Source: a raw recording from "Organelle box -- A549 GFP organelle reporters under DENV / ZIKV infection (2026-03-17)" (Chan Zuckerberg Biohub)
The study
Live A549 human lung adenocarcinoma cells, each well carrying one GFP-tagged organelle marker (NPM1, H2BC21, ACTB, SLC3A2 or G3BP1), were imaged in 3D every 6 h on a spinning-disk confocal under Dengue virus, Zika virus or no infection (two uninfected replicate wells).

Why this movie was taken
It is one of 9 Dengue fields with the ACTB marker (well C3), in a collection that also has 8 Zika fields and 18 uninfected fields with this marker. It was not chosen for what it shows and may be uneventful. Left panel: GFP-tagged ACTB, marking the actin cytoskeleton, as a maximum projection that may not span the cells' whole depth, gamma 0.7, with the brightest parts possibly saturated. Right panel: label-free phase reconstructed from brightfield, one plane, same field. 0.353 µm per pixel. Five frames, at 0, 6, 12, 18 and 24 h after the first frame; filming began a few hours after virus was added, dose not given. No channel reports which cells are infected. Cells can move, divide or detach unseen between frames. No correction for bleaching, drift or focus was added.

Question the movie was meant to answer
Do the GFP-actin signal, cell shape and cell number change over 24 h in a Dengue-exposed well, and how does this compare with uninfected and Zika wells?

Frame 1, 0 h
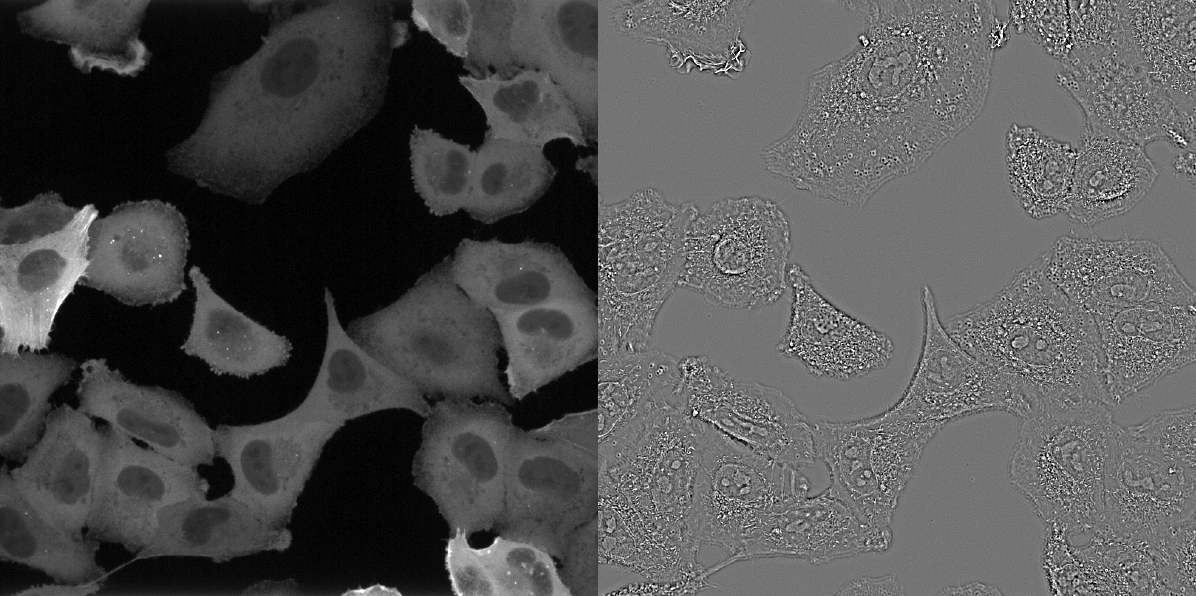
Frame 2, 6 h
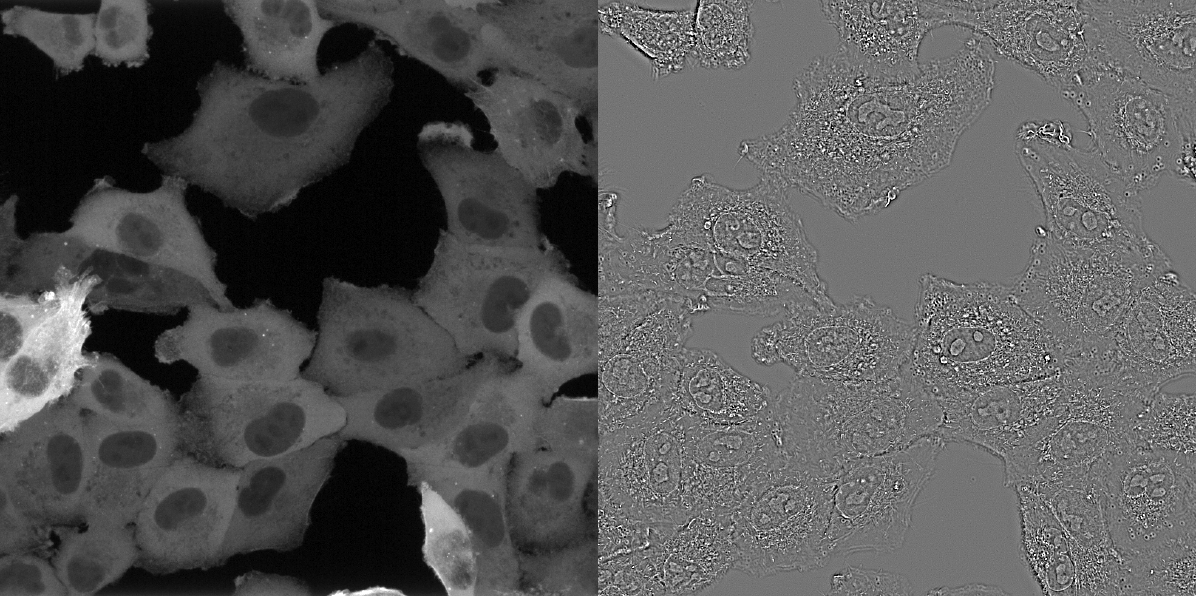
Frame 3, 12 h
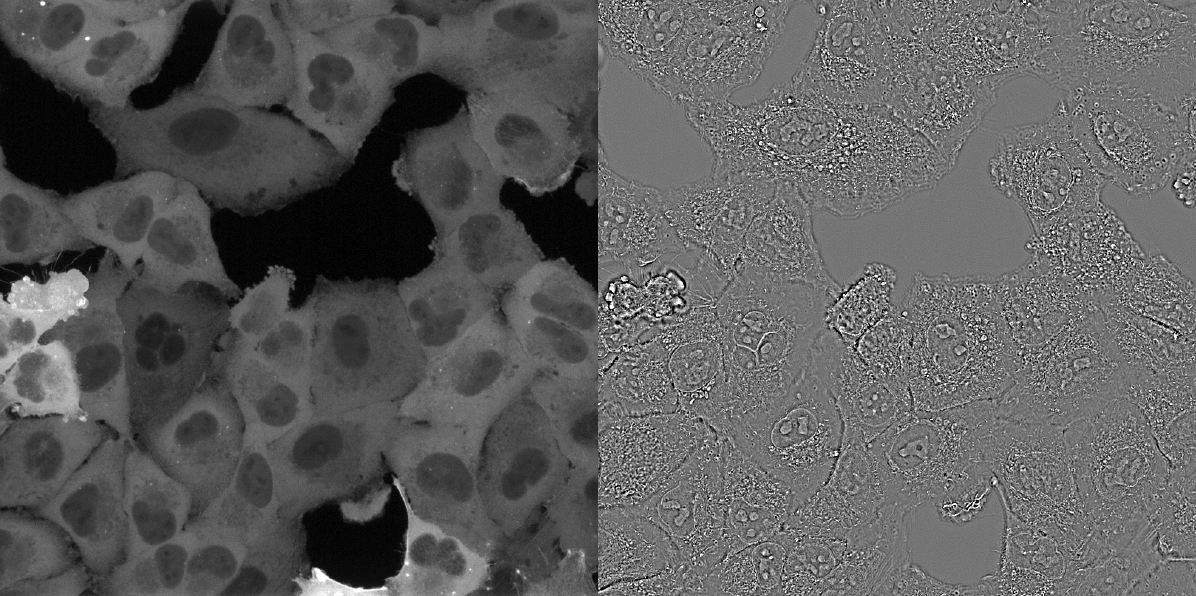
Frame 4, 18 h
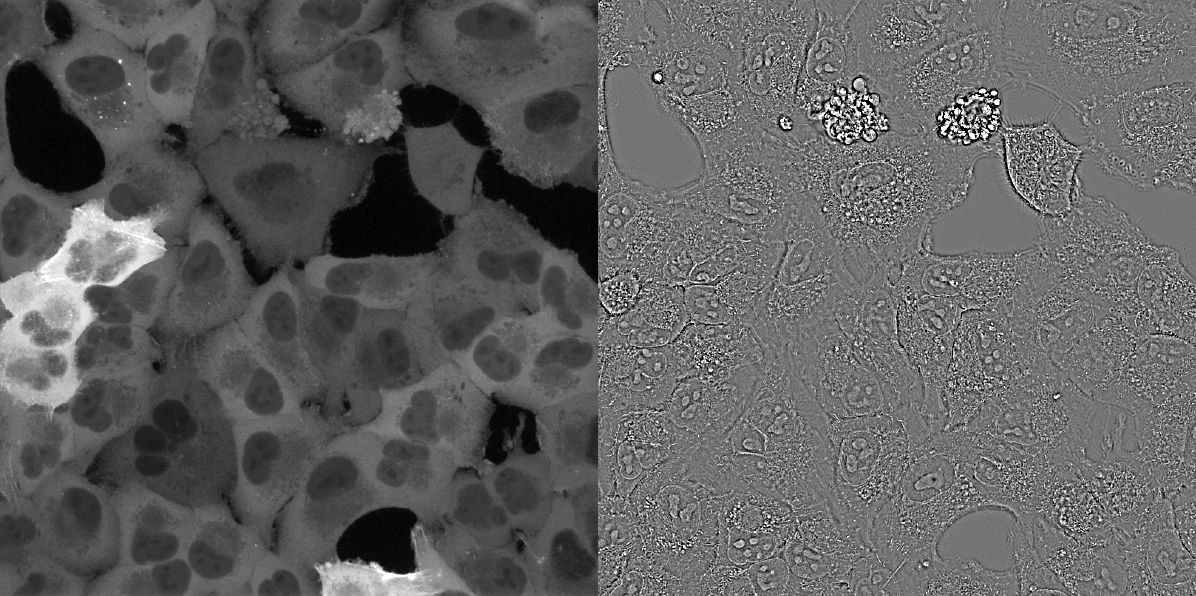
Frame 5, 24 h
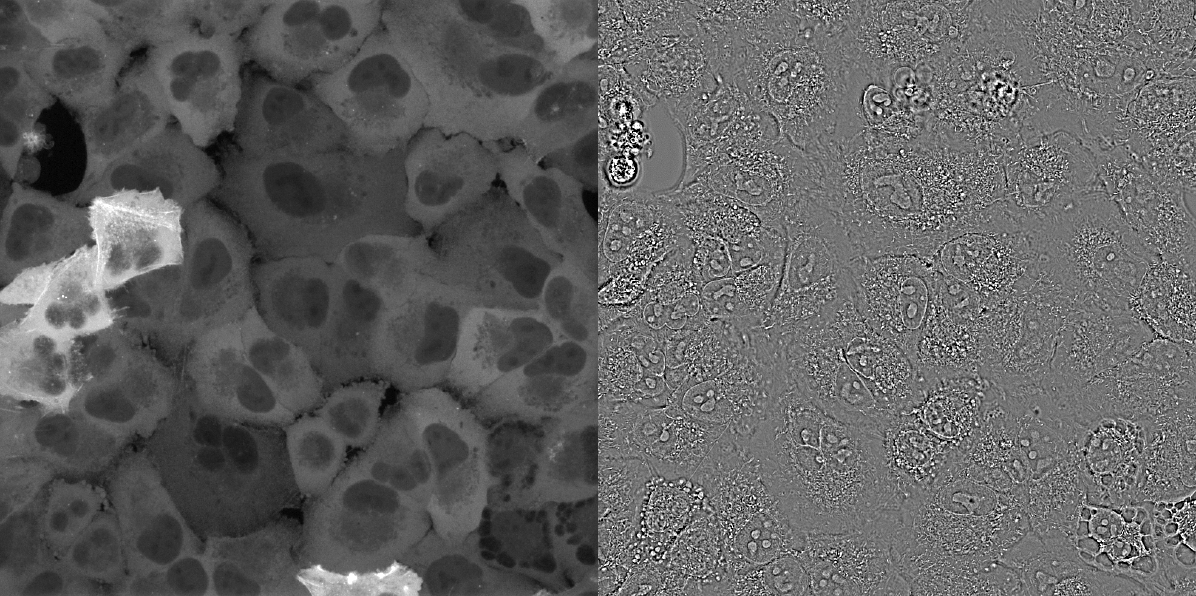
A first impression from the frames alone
Clustered cytoplasmic vacuolation appears in three adjacent cells within one 6 h interval. The frames show closely packed clear vacuoles, sharp in phase and excluding GFP-ACTB, filling three touching cells. At least two keep a nucleus, so these are not apoptotic fragments. No comparably vacuolated cells are visible at earlier times. According to my earlier comparison, a Zika field shows similar vacuoles and three uninfected fields do not. Flaviviruses remodel ER, and Zika is known to cause ER-derived vacuoles in other cells. Adjacency could mean cell-to-cell spread of infection, sisters sharing one infection, or a local stress. Macropinosomes or swollen endolysosomes would look the same here.

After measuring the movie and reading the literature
Late bubble-filled cells appear in virus-exposed wells
At 24 h of filming, bubble-filled lung cells were seen in all four virus-exposed fields examined (three Dengue from one well, one Zika) and in none of two uninfected fields, but nothing here shows that the virus or any particular organelle made the bubbles.

What could not be tested comes first: no channel marks virus, ER or endolysosomes, and there is one well per virus. Cause and organelle therefore remain inference.

The vacuoles themselves are real. At 24 h in the lower right corner, three neighbouring cell bodies contain phase-clear compartments that match holes in GFP-actin. The lower one is ringed by them, the right one is cut by the frame, and the upper one has few. Separable holes are roughly 2 to 6 µm across. Nuclei with nucleoli persist. The four earlier frames show none there, although the cells cannot be tracked between frames.

Processing is unlikely to have made them. A maximum projection tends to hide a vacuole rather than create one, and the single-plane phase image shows the same outlines independently. The projection cannot, however, always distinguish a vacuole from a crevice, and it may miss cytoplasm outside the sampled depth. Sampling every 6 h makes onset look abrupt, and the film ends before any fate is visible.

At 24 h, vacuolated cells occur in 4 of 4 virus-exposed fields and 0 of 2 identified uninfected fields; a third, identified only by folder numbering, also has none. DENV_1 has about five candidates, one without GFP holes, while DENV_5 has a single weaker case. Zika cells without GFP also show them, so the reporter is not required. In shuffled crops I called 13 of 40 virus-exposed and 1 of 30 uninfected; the 13 are about 11 objects, some doubtful, and the one was a crevice. Three of the 13 came from 18 h. Three automatic measures failed to separate conditions, and by dark-phase fraction DENV_5 fell below two uninfected fields.

The best explanation is a late flavivirus cytopathic effect, perhaps ER swelling. A review describes ER-derived vacuoles and paraptosis-like death under Zika, infected myoblasts vacuolate, and Dengue triggers unfolded-protein-response markers in A549. Macropinosomes, endolysosomes and a well effect remain open. Spread between neighbours is not supported, since most DENV_1 candidates lie apart and clustering was not tested.

The record mentions no vacuoles and has no paper. What may be new is the Dengue A549 case; I found no description, but the main Zika paper could not be opened. I score it as a new case of a known kind. Blind counts in all 35 ACTB fields with antigen, ER and endolysosomal markers would decide it.

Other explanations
1. Well effect (medium, inoculum components, plate position, local stress) independent of replication, about 17%. For: one well per virus; mock treatment unknown. Against: seen in two virus wells, in 0 of 2 uninfected wells sampled, and late. 2. Macropinosomes or swollen endolysosomes as the organelle, about 40%; compatible with infection and not separable here. For: rounded, phase-clear, large. Against: nothing decisive. 3. Extracellular crevices around retracting cells, about 8% for the group, higher for the peripheral compartments of the lower main-movie cell. For: they lie at the cell edge, and a crevice fooled my scoring once. Against: septate honeycombs inside single cells in DENV_1; residual GFP in the holes, though this could be blur. 4. Apoptotic or overlying debris: under 3% for the main finding, but plausible for scored crops 50 and 54, which lack GFP holes. Blebbing cells elsewhere are bright in phase. 5. Lipid droplets, under 5%: interiors are flat or dark rather than bright in phase.

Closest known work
Nearest opened: PMC6971992 (matching passages read), a review stating that Zika gives extensive ER-derived vacuoles and paraptosis-like death, citing Monel 2017. Same: large cytoplasmic vacuoles under a flavivirus. Left as possibly new: Dengue, A549, live phase with GFP-actin exclusion. PMC7508361 (opened): Zika in human myoblasts, vacuolation by electron microscopy at 48 h; other virus and cell type. PMC2045667 (opened): Dengue and unfolded-protein-response markers in A549; no vacuole passage found by word search. PMC9640912 (opened): live ER reporter in Dengue infection; no match for 'vacuol' or 'A549'. PMC9431523 (opened): Zika cytopathic effect in A549 by impedance; no vacuole description in the passages returned. Monel et al. 2017, PMC5470047: tried, not available; whether it tested Dengue is unknown to me. Not opened: PMC8121593 (abstract), Dengue exposure vacuolates monocytic phagocytes; PMC9555206 and PMC7697661 (abstracts), vacuoles in Zika-infected neural progenitors.

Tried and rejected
Measurements against or unhelpful. (a) GFP-hole plus phase-rim detector: at 24 h Dengue 35, 35, 58; Zika 52; uninfected 32, 39, and 48 in other9; no separation, and counts rise over time in uninfected fields too. (b) Closed-contour phase detector: missed the visible vacuoles, so its near-zero counts are uninformative. (c) Dark-phase fraction, maximum at 24 h: DENV_8 0.237, DENV_5 0.111, DENV_1 0.234, ZIKV_5 0.194; uninfected 0.086, 0.160, and 0.169 in other9. DENV_5 is below two of three uninfected fields, and ZIKV_5 was highest at 6 h (0.300), before vacuoles were visible. It responds to rounded, blebbing and edge cells and was used only to nominate crops. (d) Crop scoring was semi-blind, since I had already seen the fields, took only five windows per frame and gives no per-cell frequency; overlapping and doubtful crops are listed above. Frames 1-3 of the uninfected fields and of DENV_5 were not inspected by eye. Opening uninfected2_8 was refused; view_frames did not know other9.

